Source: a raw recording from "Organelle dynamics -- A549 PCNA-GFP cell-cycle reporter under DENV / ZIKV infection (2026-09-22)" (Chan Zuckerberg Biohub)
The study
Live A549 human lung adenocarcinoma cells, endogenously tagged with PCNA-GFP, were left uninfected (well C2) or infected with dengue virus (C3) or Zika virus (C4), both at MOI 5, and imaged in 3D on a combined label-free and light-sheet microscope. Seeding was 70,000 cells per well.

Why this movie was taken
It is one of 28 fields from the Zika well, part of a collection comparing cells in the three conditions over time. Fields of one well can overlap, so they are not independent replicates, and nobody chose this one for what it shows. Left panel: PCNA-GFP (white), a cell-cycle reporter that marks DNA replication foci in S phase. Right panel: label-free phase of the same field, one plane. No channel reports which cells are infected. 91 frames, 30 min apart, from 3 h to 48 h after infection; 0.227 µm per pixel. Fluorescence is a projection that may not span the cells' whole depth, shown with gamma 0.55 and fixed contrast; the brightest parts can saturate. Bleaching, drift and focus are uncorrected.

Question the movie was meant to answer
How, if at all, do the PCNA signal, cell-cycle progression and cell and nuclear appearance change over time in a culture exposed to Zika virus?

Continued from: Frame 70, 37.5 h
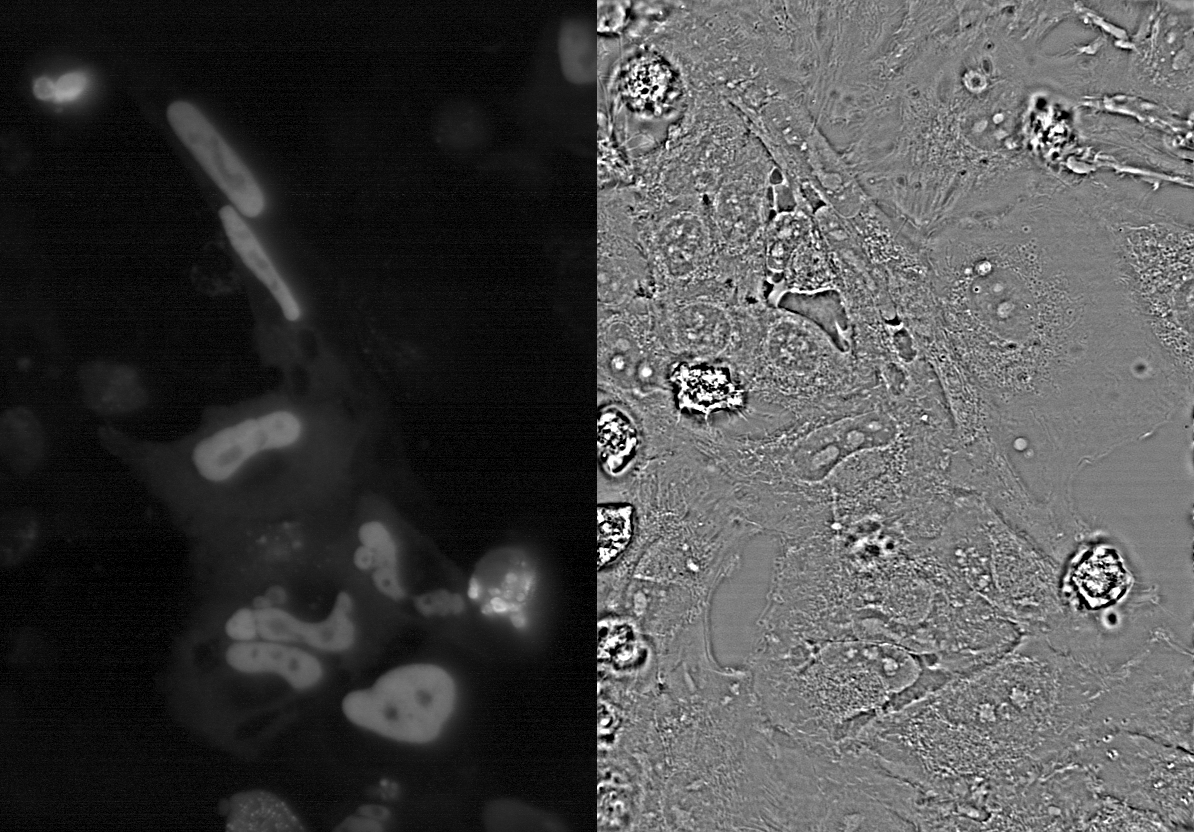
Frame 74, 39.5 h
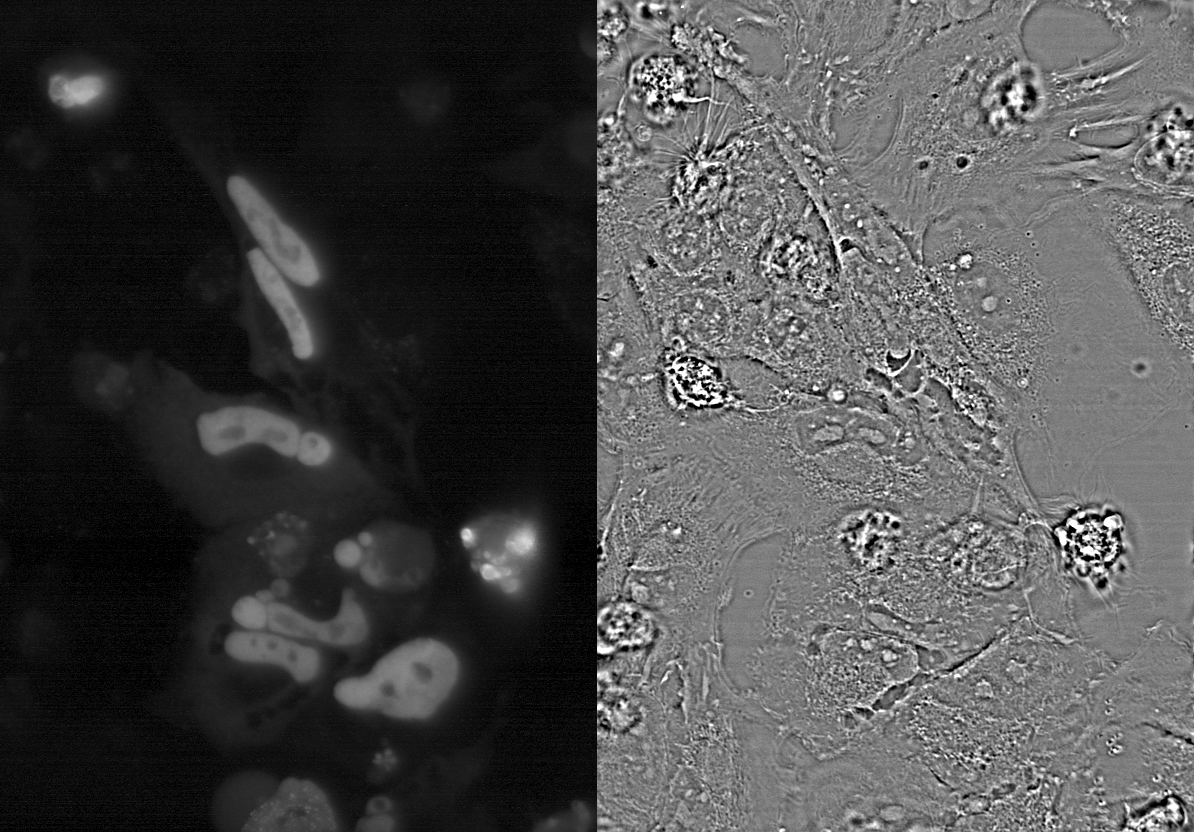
A fourth PCNA-GFP-expressing cell, whose nucleus was already knobbed and fragmented at 37.5 h, probably dies by a different route. By 38.0 h it has pulled in and become granular, and its nuclear PCNA is reduced to one or two smooth balls beside a dim, diffuse body. By 39.0-39.5 h that body is round and pale with little refractility, unlike the condensed bright clumps of earlier deaths. This fits swelling and leakage through failing membranes. Abnormal mitosis with surviving micronuclei is possible, but no daughters form.

The nucleus above it pinches off a round lobe between 38.5 and 39.0 h, still touching it at 39.5 h. Bending around a PCNA-poor zone could squeeze it through a weak lamina.

The lower-edge cell is still in probable G2, about 8 h after S, its nucleus now extending a lobe, so the G2 delay is lengthening. The bottom-edge nucleus retains replication foci. Two PCNA-GFP-poor cells at the upper left round up by 39.0-39.5 h, one on retraction fibres; mitosis and early death cannot yet be separated.

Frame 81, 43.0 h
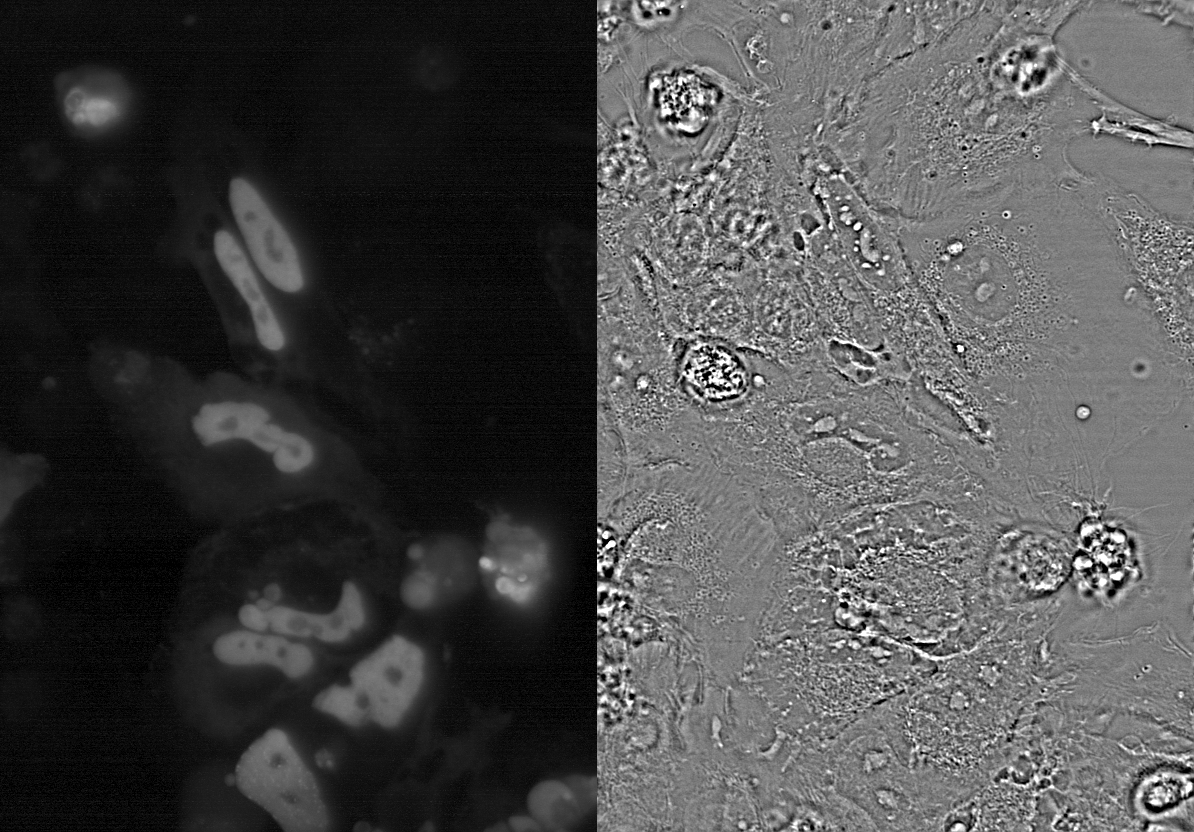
The cell with the curved nucleus probably absorbs or spreads over its dead neighbour's remains while its own PCNA-poor zone expands. The dim, spotted remnant loses its compact granular form after about 41 h and is largely gone by 43.0 h, when a large, clearly bordered granular zone fills the nuclear concavity. Engulfment could explain this, as could growth of a viral replication compartment or a vacuole; no marker separates them. The swollen corpse beside it fades further and shifts against the brighter dead cell, consistent with lost adhesion.

The nucleus above keeps its round lobe, but by 42.0-43.0 h a neck joins it to the main body, so my "pinched off" reading was too strong.

The lower-edge cell still has not divided about 11.5 h after S, and its nuclear margin becomes jagged, suggesting lasting G2 arrest with distorting forces. The bottom-edge nucleus loses its distinct foci by about 42 h, probably ending replication. One upper-left PCNA-GFP-poor cell flattens, daughters unclear; the other stays rounded over 3.5 h, favouring arrest or death.

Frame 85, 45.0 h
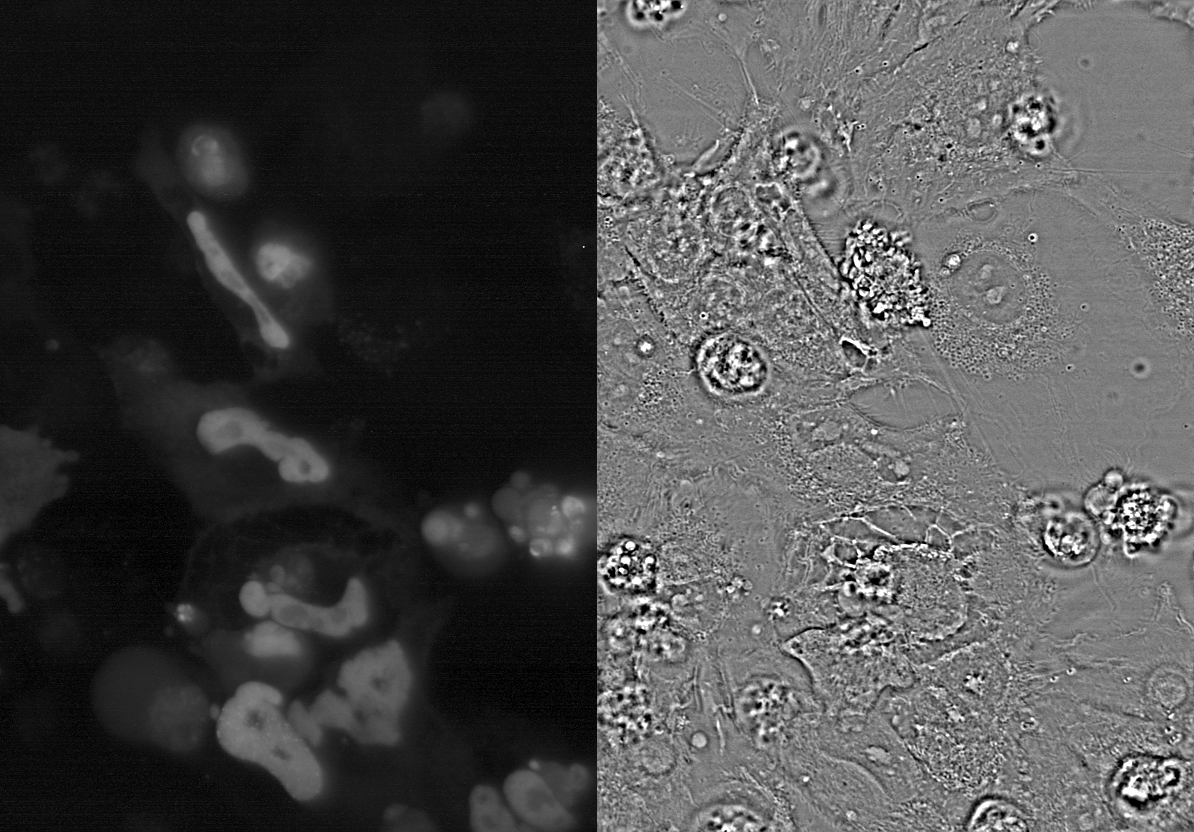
Two more PCNA-GFP-expressing cells collapse, at different speeds. Of the two smooth nuclei lying side by side above the group, the broader is intact at 44.5 h, but by 45.0 h it is a small, bright clump in a retracted, heavily blebbed cell. The speed suggests apoptosis, though respreading is not yet excluded. This cell showed no replication foci or division since 3 h, so neither S phase nor mitosis is needed for collapse. Its slender neighbour's nucleus meanwhile stretches into a thin dumbbell. The cell beneath the curved nucleus fails more gradually: it retracts at 43.5 h as its nuclear PCNA turns patchy, then its nucleus compacts and loses clear nucleoli while cytoplasmic PCNA rises, through leakage or cell contraction. The older swollen corpse loses its anchorage and shifts away from its bright companion at 44.5 h, returning by 45.0 h.

In the curved-nucleus cell, strands now separate clear spaces within the zone, and small, round PCNA-containing bodies collect there. This favours vacuolation, perhaps with engulfed debris or nuclear fragments, over a viral replication compartment alone; Zika is known to drive ER-derived vacuoles in other cells [PMC6971992].

The lower-edge cell's nucleus grows more lobed, still undivided 13.5 h after S. The bottom-edge nucleus bends and shows sparse fine specks, possibly repair sites or residual forks.

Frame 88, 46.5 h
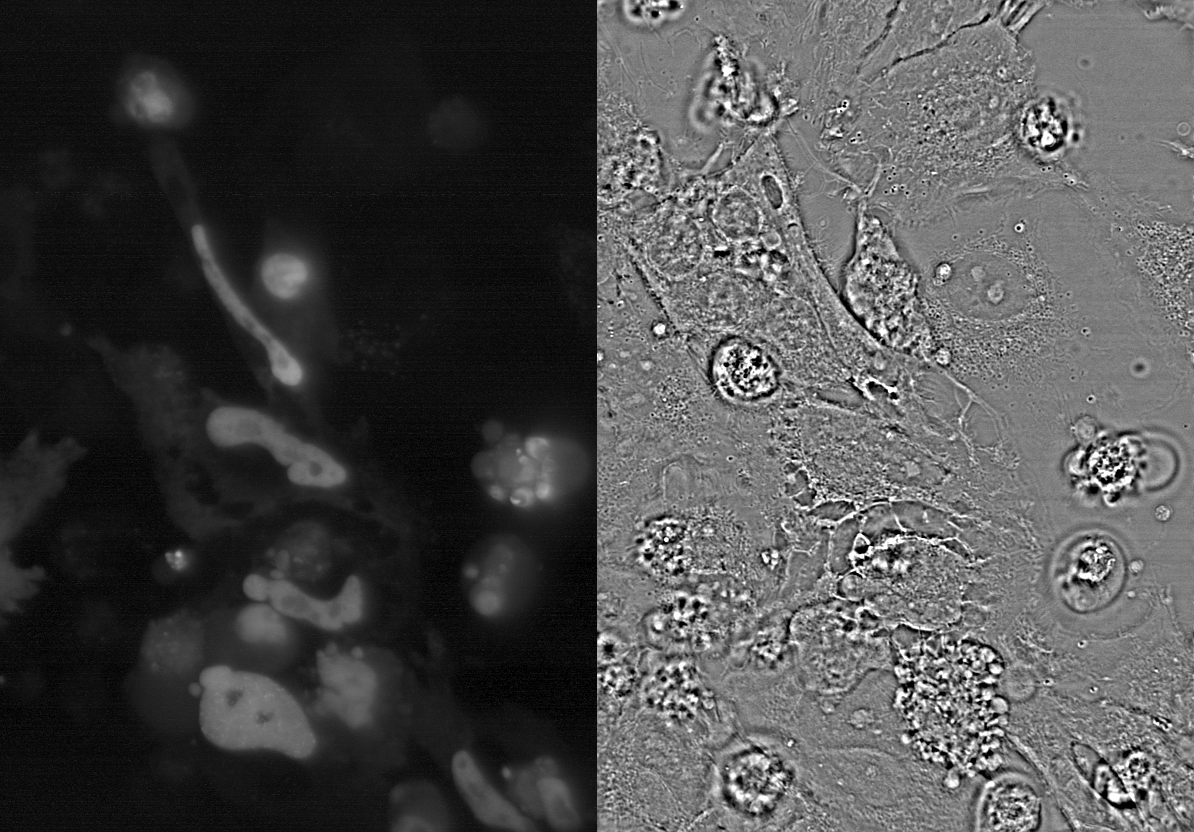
The lower-edge cell's prolonged probable G2 arrest ends in collapse rather than division, about 15 h after S phase. It is still flat with a jagged nucleus at 46.0 h; by 46.5 h the whole cell is retracted and covered in blebs, its nucleus contracted beside small PCNA-containing bodies. PCNA stays concentrated instead of filling the cell, arguing against mitotic entry and for apoptosis-like death. Unresolved DNA damage or viral stress could explain both arrest and death, but neither is reported.

The upper cell that collapsed at 45.0 h loses most of its blebs and elongates on its attachments while its nucleus stays compact and round, so its fate is open: it may be dying slowly. Its neighbour's nucleus thins further.

The swollen corpse separates from its bright companion by 46.0 h and floats as a pale sphere with its granules drawn to one side. It still holds a broad PCNA haze around a brighter ball, so it has detached and swollen without yet losing all its soluble contents. The bottom-edge nucleus unbends and broadens but keeps its specks, so the deformation was partly reversible. Vacuole-like gaps persist around the curved nucleus.

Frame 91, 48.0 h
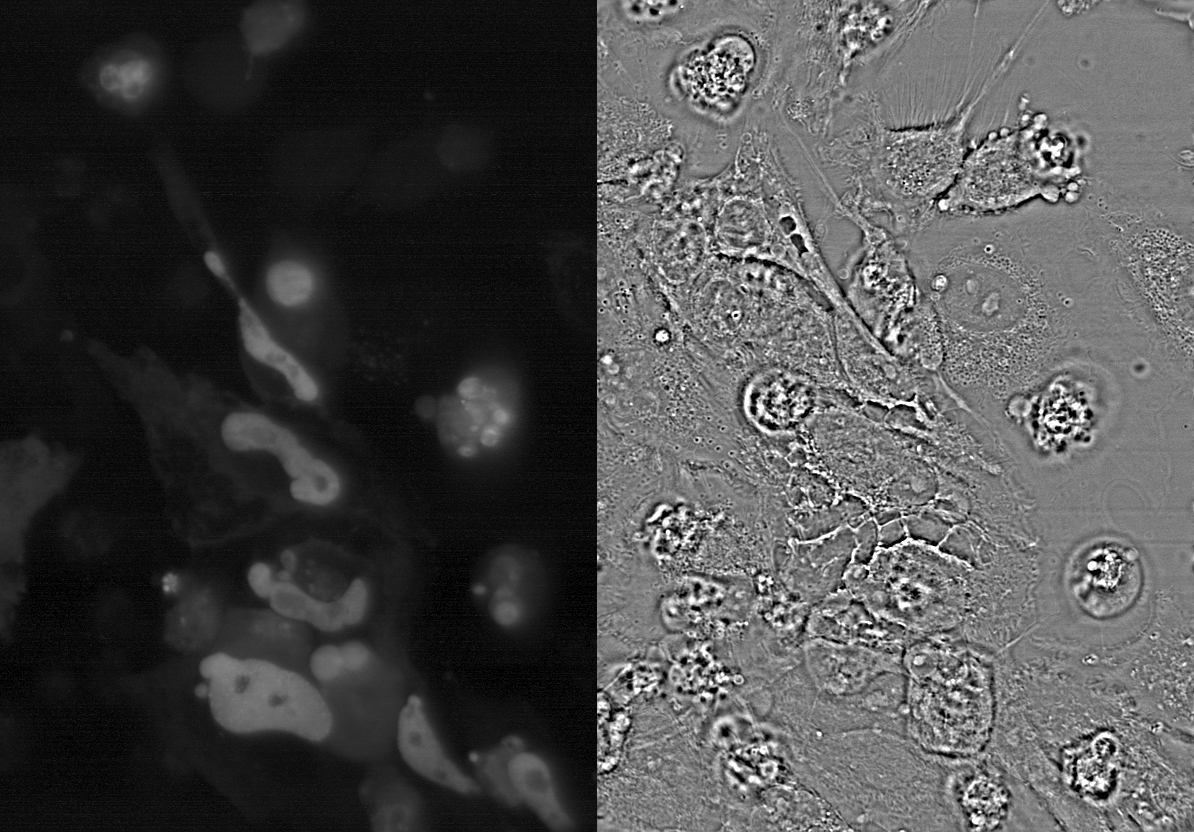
The lower-edge cell passes from apoptosis-like collapse to probable secondary lysis. Its PCNA breaks into bright, round bodies beneath ballooning blebs at 47.0 h. The blebs then largely disappear, and by 48.0 h a pale, sharply bordered cell holds a few PCNA balls in a diffuse haze, as expected when failing membranes let soluble protein spread. The cell beneath the curved nucleus loses its compact nuclear PCNA between 47.0 and 47.5 h, leaving a broad haze, so its nuclear barrier has probably failed too.

The upper collapsed cell does not round up or break apart. It stays elongated and granular, with a small, round, evenly bright nucleus, 3 h after it collapsed. Lasting nuclear condensation suggests it is dying, but the movie ends before the outcome is clear. Its neighbour's nucleus pinches to a thread between a small upper lobe and a widening lower one.

At the upper right, a flat PCNA-GFP-poor cell rounds on retraction fibres at 47.5 h and becomes two probable daughters by 48.0 h. Division can therefore probably still occur amid widespread late death, whose viral cause remains unproven without an infection marker.

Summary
PCNA clamps form foci on replicating DNA, return to a diffuse nuclear pool after S phase, and spread through the cell when the nuclear envelope breaks down at mitosis. Through about 24 h, this reporter followed working cell cycles. The lobed cell entered S phase at 5.0 h, finished about 12 h later and had divided by 21.0 h. Its two neighbours divided at about 9.5-10 h and 14-14.5 h, and another PCNA-GFP-expressing cell probably divided at 22-24 h. G2 lasted about 2-3.5 h. Three cells entered S at 15.0-15.5 h (two) and 22.5 h (one).

None of the six daughters born to the three central cells was seen to replicate, although they were followed for 15 to 33 h. From about 24 h, several nuclei bent, lobed or stretched, some around PCNA-poor cytoplasm. PCNA-GFP-expressing cells then collapsed from 29.5 h onward, including one in S phase and others with smooth PCNA. The lower-edge cell left a 16 h S phase at 31.5 h but did not divide, collapsing at 46.5 h. The last clear replication pattern faded by about 42 h. By 48.0 h, shrunken or leaking cells lay among flat survivors and two probable newly divided, PCNA-GFP-poor daughters.

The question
The movie answers partly. It clearly shows change over time: replication foci and division early (3.0-24.0 h), daughters that stay smooth, deformed nuclei (24.0-28.0 h), then death (29.5-48.0 h) and one prolonged probable G2 (31.5-46.5 h). After the probable division at 22-24 h I found no further division of a PCNA-GFP-expressing cell, but few such cells were available. PCNA-GFP-poor divisions at 26-28 h and probably at 47.5-48.0 h argue against a universal block.

Three uninfected fields differ. They become crowded, still contain S-phase nuclei at 48 h and mitoses late in the movie, and lack the widespread collapse seen here. Two uninfected daughters entered S about 8 h after mitosis. A second Zika field and one dengue field also accumulate rounded, dying PCNA-GFP cells. Because the uninfected fields share the display and timing, light exposure or the tag alone is a poor explanation for the deaths, and infection is the likeliest one. The movie still cannot assign any single event to Zika: infection is unmarked and each condition is one well. Lobed nuclei and cytoplasmic PCNA after division also occur in uninfected cells, so these are not signs of infection by themselves.

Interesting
1. Cells already in S phase mostly finished it, yet their daughters did not start again: all six kept smooth PCNA, where the two measured uninfected daughters replicated by about 8 h. This could be a G1 arrest from interferon or ER stress, or arrest inherited from the slow maternal S phase. The absence of foci is secure; six related cells and one control pair make the comparison suggestive. Score the interval from mitosis to S in all fields, with viral antigen, p21 and p53 staining.

2. The lower-edge cell remained 4N-like by its PCNA history for about 15 h after S phase, then died. This could be a DNA-damage checkpoint or viral stress. The delay is fairly secure; its cause is not. Combine PCNA with a FUCCI or cyclin B1 reporter, stain γH2AX and viral antigen, and test ATR/Chk1 or Wee1 inhibition.

3. Nuclei curved around PCNA-poor cytoplasm, and one such zone became vacuole-like by 45-48 h. In A549 cells, Zika replication vesicles gather on one side of the nucleus, in most infected cells by 24 h [PMC13288479], and Zika can cause ER-derived vacuoles [PMC6971992]; engulfed debris is also possible. I have moderate confidence in vacuolation but low confidence in its origin. Use ER, lysosome and lamin markers, dsRNA or NS3 staining, and correlative electron microscopy.

